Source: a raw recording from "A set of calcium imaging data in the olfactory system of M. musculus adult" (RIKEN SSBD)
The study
The authors use in vivo two-photon GCaMP imaging at several levels of the adult mouse olfactory system to compare activity during nasal airflow and during odors at several dilutions.

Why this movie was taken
It is one trial of a series that also includes increased-airflow trials; it was not picked for what it shows. The odor is amyl acetate 1:2000 (inferred from the file label), with artificial sniffing, one cycle per 0.6 s (inferred). The field is described as olfactory bulb glomeruli, mitral/tufted cell dendrites (inferred); GCaMP variant not recorded. Both panels show the same 429 x 24 µm strip. Top: fluorescence (gray), fixed contrast. Bottom: dF/F against the mean of 36-41 s, blurred by 4 µm: black no change, red +30%, yellow +80%, white +150% or more, blue -25%, cyan -50%. There are 265 frames, 0.106 s apart, each the mean of 3 scans, covering 36.0-63.9 s of a 70 s recording. Stimulus times are not recorded; onset near 43 s is inferred from sampled trials of the series, and no offset is given. Detector offset was not subtracted, and motion and bleaching are uncorrected, so tissue shifts or drift can look like dF/F changes.

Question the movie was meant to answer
Does fluorescence in the strip change around the inferred odor time, where, in which direction, and does it follow the sniff cycle?

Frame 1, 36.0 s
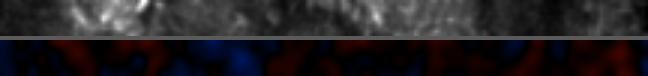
The strip most likely crosses several olfactory bulb glomeruli, where mitral and tufted cells spread their dendritic tufts. In the mouse, sensory neurons carrying the same odorant receptor converge on the same few glomeruli and release glutamate onto these tufts, while local interneurons inhibit both the sensory terminals and the tufts. Depolarization lets calcium into the dendrites and GCaMP brightens, with a lag that blurs fast events. The artificial sniff pulls air over the epithelium about every 0.6 s; because many sensory neurons also respond to the mechanical force of airflow, the bulb can carry a breathing rhythm without odor. Dilute amyl acetate should add drive only in glomeruli whose receptors bind it, and may suppress others through inhibition.

Now, some seven seconds before the inferred onset, the tissue appears to be at rest. Baseline GCaMP signal is uneven, with two brighter, textured territories that are probably dendrite-rich neuropil separated by dimmer tissue, though brightness also depends on expression and depth. Departures from baseline are weak, patchy and of both signs, including a modest dip beside the brightest territory; noise, slight tissue movement or ongoing activity could each produce this. A single frame cannot show sniff coupling.

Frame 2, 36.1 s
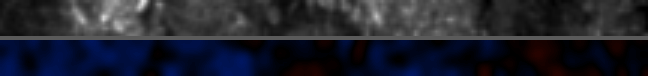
The glomerular tissue is probably still at rest, and no odor-like response appears. Within one 0.1 s step, fluorescence slips about 7% of baseline across the brighter territory nearest one end, and by smaller amounts in its dimmer neighbour and the second bright territory, while the far end stays mixed with small positive patches. The dip crosses territories that probably belong to different glomeruli, and in the first territory it exceeds the frame-to-frame noise.

The dendritic texture keeps its place to within about 0.1 µm, so sideways tissue movement is a poor explanation, though a slight change in depth is still possible. A fall of this speed is possible for calcium leaving the tufts if a sizeable part of the resting signal depends on calcium and the indicator is fast: GCaMP6f decays in about 0.15 s in cortical neurons [PMC7378796], but the variant here is unknown. The trough of a sniff-locked rhythm, with less airflow-driven input to the tufts, could look like this, and would have to recur about every 0.6 s. Broad inhibition would be a guess from a single step.

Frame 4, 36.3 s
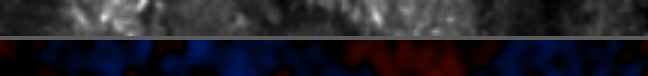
The second bright territory may be receiving a brief pulse of excitatory input: its fluorescence moves from near or slightly below baseline to modestly above it, probably by less than 30%, almost entirely in the last 0.1 s. The rise fills most of this territory and stops close to its edges, as expected if one glomerulus's tufts share input from the same sensory neurons. A rise this quick is plausible for GCaMP. With odor not expected until about 43 s, airflow-driven or spontaneous input is the likelier source.

The territories no longer move together. The dip around the first bright territory deepens slightly, then partly recovers, while the far end slips weakly below baseline. This argues against one uniform brightness change, but a tilt or depth shift of the tissue could still produce opposite signs. One frame of modest change cannot establish an event; a sniff-driven rise should return in this same territory near 36.9 s.

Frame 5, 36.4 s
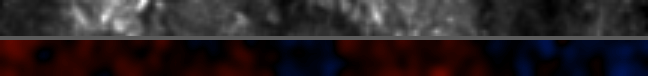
The tufts of several glomeruli may now be sharing a weak excitatory input. The first bright territory and its dimmer neighbour swing from below to slightly above baseline within 0.1 s, while the second bright territory holds its modest rise for a second frame, making single-frame noise less likely there. Sensory input paced by airflow could do this, since glomeruli in other bulb recordings differ in their latency within a sniff. This weakens my earlier reading of one glomerulus pulsed alone.

The dim gap between the territories stays slightly below baseline and the far end remains below it too, so the brightening is not uniform. Local inhibition could hold those regions down, but that is a guess, and tissue tilting or moving in depth would also give opposite signs. The changes remain small, probably under 30%, and comparable to the earlier flicker. A sniff origin requires the same sequence about 0.6 s later.

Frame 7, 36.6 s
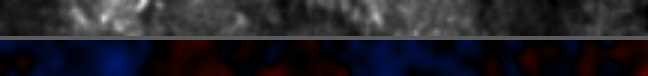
The weak shared rise in the two bright territories has ended: within 0.2 s both move from about 4% above baseline to about 4% below it, while the dimmer neighbour between them stays just above it and the far end returns to a mixture of small positive and negative patches. Fading sensory drive to the tufts would produce this order if the glomeruli follow the sniff with slightly different latencies. The first territory makes most of its drop in the last 0.1 s, which is fast but within reach of a rapid GCaMP. The dendritic texture does not shift sideways, which leaves only a change in depth as a movement explanation.

The first territory was last low at about 36.1-36.2 s, and is still on its way down now, so the sequence is compatible with a 0.6 s rhythm. One repeat cannot separate sniff-paced activity from pulsation or noise.

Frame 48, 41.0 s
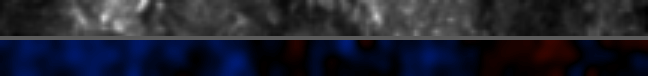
The glomerular tissue has kept its resting state for over four seconds: its dendritic texture holds the same place and average brightness, with no sustained rise or fall before the expected odor.

Around that level the tufts cycle with the sniff. The first bright territory peaks seven times between 37.1 and 40.7 s, every 0.60 s, swinging about 7-8% either side of baseline; the second swings about 4% and leads by roughly 0.1 s, as its rise did at 36.3-36.4 s. In the latest cycle both climb from a trough near 40.3 s to a peak near 40.6 s and are low again by 41.0 s. So regular a period rules out random noise and suits airflow-driven input reaching glomeruli at different latencies. In other recordings, sensory terminals and mitral/tufted cells also lock to the sniff without odor [PMC7378796].

The far end runs nearly opposite to the second territory, by only about 2%. Delayed input or inhibition might explain that. Tissue rocking sideways would not: the texture moves less than 0.1 µm through the cycle, and each territory brightens in proportion to its own fluorescence rather than at its edges. Movement in depth is not excluded. Because baseline averages these cycles, the present dip is just the trough, not suppression.

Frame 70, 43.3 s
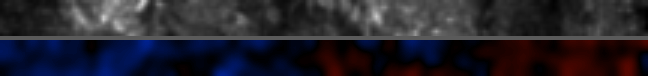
The glomerular tufts are still cycling around rest, with no sustained odor-like rise just after the inferred 43 s onset. Onset time is uncertain, and odor must still reach the receptors and recruit the tufts, so this does not rule out a later response.

In the latest cycle the first bright territory goes from a trough at 42.8 s to a modest peak at 43.1 s and is below baseline again by 43.3 s, fitting the 0.6 s sniff. The second territory only approaches baseline around 42.9-43.0 s and dips most at 43.2 s, so it again seems to run ahead, but weakly. The far end is highest at 43.3 s, as the first territory falls.

Staggered airflow-driven input could produce this order. The first territory falls nearly as fast as it rises, about 0.3 s each way; a fast GCaMP can follow that. The dim neighbour swings along at less than half the size, as a more weakly airflow-driven glomerulus would. Nothing in the texture points to sideways movement, so a depth shift with breathing is the remaining alternative.

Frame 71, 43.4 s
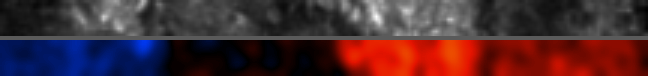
The tufts of the second bright territory are now probably receiving strong excitatory drive, the first change here that looks like an odor response. Within 0.1 s their fluorescence jumps from near baseline to roughly 25-40% above it, far beyond the earlier 4% ripple, about 0.4 s after the inferred onset. The rise fills a stretch of about 95 µm, plausible for one mouse glomerulus, and drops off sharply at both borders, while the dendritic texture brightens largely in place. That favors calcium entry over tissue movement: sensory axons with a shared receptor probably release glutamate together, depolarizing the tufts and opening calcium channels.

The far end also rises, to about 17% from an already slightly raised level; that is well above its usual cycle, so weaker recruitment is likely. The dim neighbour stays near baseline. The first territory remains below it, when its trough is due after the one at 42.8 s, so inhibition is not needed to explain it. One frame cannot yet separate an odor response from an unusually strong sniff-driven pulse.

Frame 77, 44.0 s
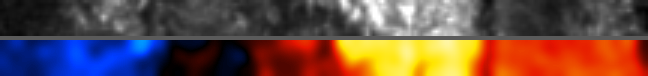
The second territory's tufts are now in a sustained odor-like response that builds in steps. Fluorescence climbs to roughly 60-70% above baseline by 43.6 s, sags slightly at 43.8 s, then rises again to about 80-100% at 44.0 s. The two rises start about 0.5-0.6 s apart, so successive sniffs probably each deliver a volley of receptor input, and the second arrives before calcium and GCaMP have recovered. Two steps only suggest sniff locking.

The first territory stays below baseline and sinks to about -20 to -28%, with no peak near 43.7 s where its earlier rhythm predicted one. Its dendrites keep their place, so this now looks like suppression rather than an ordinary trough. Interneuron inhibition is a likely cause, though reduced sensory drive is possible; in other mouse imaging, suppression of some mitral/tufted glomeruli grows with the excitation of others in the field [PMC11908152].

The far end holds near 30-40%, supporting weaker recruitment. The dim tissue bordering the active territory brightens later, from about 43.7 s, to near 20%, through slower recruitment or out-of-focus light; the neighbour beyond rises about 5% for a few frames and returns to near baseline.

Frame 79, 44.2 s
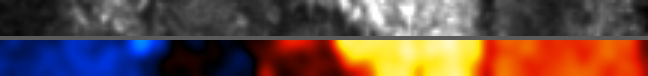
The tufts of the second territory have reached a brief plateau: after the second step, their fluorescence holds at about 90-100% above baseline for 0.2 s, with the same sharp borders and dendritic texture. Calcium entry probably roughly balances removal here, or slow GCaMP decay hides a pause between receptor volleys. If sniffs set the steps, a small sag and then a third rise should come near 44.5-44.6 s.

The first territory's suppression eases slightly, from about -21% to -17%, mainly on the side away from the active glomerulus; the patch nearest its dim neighbour stays lowest. A weak sniff-driven input riding on continuing inhibition could do this, since its earlier rhythm predicts a peak near 44.3 s, but the change is close to the frame-to-frame flicker.

The far end stays raised, near 40%, and the dim neighbour near baseline, so the responses remain distinct between territories.

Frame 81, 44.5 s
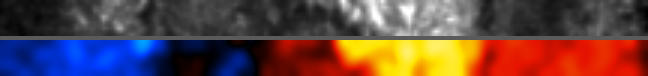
The tufts of the second territory are now probably in the gap between two volleys of receptor input. Their fluorescence sags gradually from nearly 100% to about 80% above baseline over 0.3 s, most clearly near the borders, while the core keeps its dendritic texture. A fall this gradual suits calcium being cleared and GCaMP releasing it. The sag comes about when sniff pacing predicted, but the third rise has not started; it is due within the next frame or two.

The far end eases in parallel, from about 40% to 30%, as expected if the same sniff paces its weaker drive. Before odor it cycled nearly opposite to the second territory; now the two move together. The first territory sinks again to about -23%, so the slight easing at 44.2 s was brief and suppression continues, with a small sniff ripple on it. The dim tissue between stays steady, so the field is not simply dimming as a whole.

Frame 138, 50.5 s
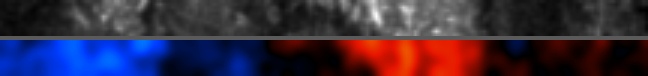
The excited glomeruli now respond less, while the suppressed one stays suppressed. First a third volley arrives: the second territory rises again to its highest level, about 100% at 44.8 s. After that every sniff still brings a pulse, but the response declines, quickly until about 47 s and then slowly, to a range of about 28-50% across the latest cycle. Each pulse shrinks from about 30% peak to trough in the first sniffs to about 20% by 49-50 s, and the sustained part falls further. Receptor adaptation or inhibition of sensory terminals could do this; with repeated odor, others saw mitral/tufted output decline while terminal input stayed fairly stable, pointing to the bulb [PMC8474650]. Fading odor is also possible because offset is unknown.

The far end drops from about 40% to between 3 and 12%, pulsing in step with the second territory rather than against it as before odor. This fits odor-driven input replacing its weak resting rhythm, and odors are reported to shift the phase of airflow-driven oscillations [PMC12506969].

The first territory still sits near -20 to -27%, so suppression does not track the size of its neighbour's response. It still peaks every sniff, about 0.1 s after the second, but its ripple is less than half the resting size. Its dim neighbour slips about 6-7% below baseline, mostly within 1.5 s, too quickly for bleaching alone; weak suppression is likelier.

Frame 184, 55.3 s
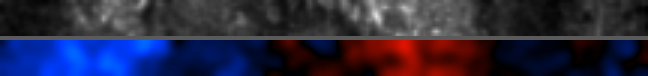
The second territory's tufts still pulse with every sniff, on a slowly shrinking sustained signal. Across the latest full cycle their fluorescence climbs from about 22% above baseline at 54.7 s to about 40% at 54.9 s, then falls over about 0.4 s to 14% at 55.3 s. Compared with 50.5 s, both peaks and troughs are lower (peaks about 50% to 40%, troughs about 28% to 20-22%, with the present one lower still), but pulse size has held near 20%. Receptor volleys therefore probably still arrive at similar strength while less calcium carries over between them. Adaptation or inhibition of sensory terminals could do this, as could fading odor.

The rise is quicker than the fall and the texture stays in place, which suits GCaMP.

The far end pulses weakly with it, from near 2% to about 9% and back to just below baseline. The first territory stays suppressed, easing from about -23% to -16% near 55.0-55.1 s, slightly after the active peak, and sinking again to -24%. Such lasting suppression suggests continuing inhibition or reduced drive. Its level has not crept steadily down, so bleaching is a poor explanation.

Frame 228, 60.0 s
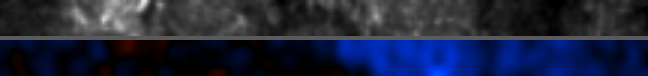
The odor response ends within about half a second, so odor drive probably stopped close to 55.3 s. The second territory's last pulse peaks at 54.9 s; no pulse follows when the next sniff is due, and the tufts fall straight through baseline at about 55.6 s to an undershoot of about -18% by 56.8 s, with almost no ripple. Adapted sensory neurons, lingering inhibition or an after-hyperpolarization could produce this. The far end undershoots too, to about -14% near 57.5 s, and has eased to about -9% by 60.0 s.

The first territory is released as the excitation goes: it jumps from about -24% to -8% between 55.3 and 55.7 s, and its full 7-8% sniff ripple returns with the old timing. Its cycle average still lies some 5-6% low until about 58 s, then nears rest.

The dim neighbour, weakly suppressed during odor, rebounds about 8-10% above baseline from 55.5-55.7 s, and pulses with the sniff above rest for about 3 s before settling. Release from inhibition that outlasts its cause, or an odor-off input, could do this. Recovery here and in the first territory argues against bleaching, which would not spare them, as the cause of the undershoots.

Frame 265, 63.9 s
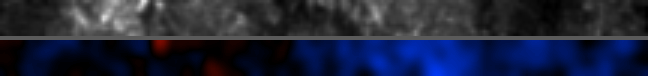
The glomeruli are still in their split post-odor state. The second territory's tufts remain about 12-17% below baseline with only a faint ripple, little over 1% either side, a third of its size before odor. Their average has barely recovered in nearly four seconds. The first territory still cycles around rest: it rises from a trough near 63.2 s to a peak at 63.5 s, mostly within 0.1 s, sinks to another trough by 63.8 s, and is recovering by 63.9 s.

That interval fits the 0.6 s sniff, so airflow has probably not stopped. The second territory's near silence is then better explained by weakened sensory drive, through adapted receptor neurons or inhibited terminals, than by missing sniffs. A long after-hyperpolarization seems less likely.

The far end is easing, from about 9% to 7% low on average. The first territory, its dim neighbour and the tissue between average within 3% of baseline, so uniform bleaching is a few percent at most and cannot produce the second territory's deficit. Lasting inhibition and weakened input remain unseparated.

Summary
In each glomerulus, sensory axons sharing a receptor excite mitral and tufted tufts, while interneurons inhibit both terminals and tufts. GCaMP reports the resulting calcium with a lag. From 36.0 to about 43.3 s the tufts rippled around rest every 0.60 s, about 7-8% either side in the first territory and 4% in the second, probably from airflow-driven input. At 43.4 s the second bright territory was abruptly excited, stepping with successive sniffs to about 100% above baseline by 44.1-44.8 s; the far end rose to about 40%. The first territory began sinking at nearly the same time, and stayed about 20-28% below baseline with its ripple halved. Excitation then declined, to 28-50% across a cycle near 50.5 s and 20-40% near 54-55 s, while each sniff still brought a pulse of about 20%. Adaptation or inhibition of terminals are likely reasons. After the last pulse at 54.9 s the response ended: the second territory fell through baseline at about 55.6 s to -18% by 56.8 s, the first was released and regained its full ripple, and the dim neighbour rebounded about 10% above rest for some 3 s. The second territory was still about 15% low, with only a faint ripple, at 63.9 s.

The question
This movie answers it clearly for place and direction, and well for a rhythm at the sniff period. Fluorescence changes at 43.4 s, close to the inferred onset: up strongly in the second territory, up weakly at the far end, down in the first, and little in the dim neighbour until its rebound near 55.6 s. Frames 43.4, 44.0, 50.5 and 55.9 s show this. The 0.60 s rhythm runs through the whole movie and keeps its timing in the first territory, while its size changes by territory: larger in the second during odor and nearly gone afterwards, halved in the first during odor. At the far end it reverses phase during odor and then reverts. Sideways movement is below 0.1 µm per cycle and does not explain the ripple; movement in depth is not excluded, but would not readily give these separate changes. Sniff times were not recorded, so locking rests on the period. In the airflow trial of the same field, the first territory rises by about 15% instead of falling and the far end keeps its phase, so these effects are not general to any stimulus. One trial cannot prove that odor was the cause.

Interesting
1. Suppression outlasts strong excitation. The first territory stays low for about 12 s while its neighbour's response weakens, then recovers within half a second of the excitation ending. This could mean sustained inhibition, or reduced sensory drive during odor. The suppression is fairly certain, the mechanism is not. Suppression that scales with excitation elsewhere is known in mitral/tufted glomeruli [PMC11908152]. Image calcium or glutamate release in sensory terminals alongside the tufts, and block GABA receptors locally.

2. The first territory may be tonically active at rest. A fall of over 20%, together with a halved ripple, implies that baseline fluorescence includes ongoing calcium, perhaps airflow-driven; its rise in the airflow trial fits. Moderately sure; the uncorrected detector offset probably makes the true fall larger. Stop the artificial sniffing without odor and see whether fluorescence falls similarly.

3. The excited territory nearly loses its ripple afterwards, while the first regains its own. Adapted receptor neurons could have lost airflow sensitivity too, or their terminals may stay inhibited. Moderate confidence in the loss, low in the cause: other territories return to within 3% of rest, so bleaching is minor, and after increased airflow the same territory keeps most of its ripple. Record longer, follow recovery, interleave blank trials, and compare odor dilutions with terminal imaging.

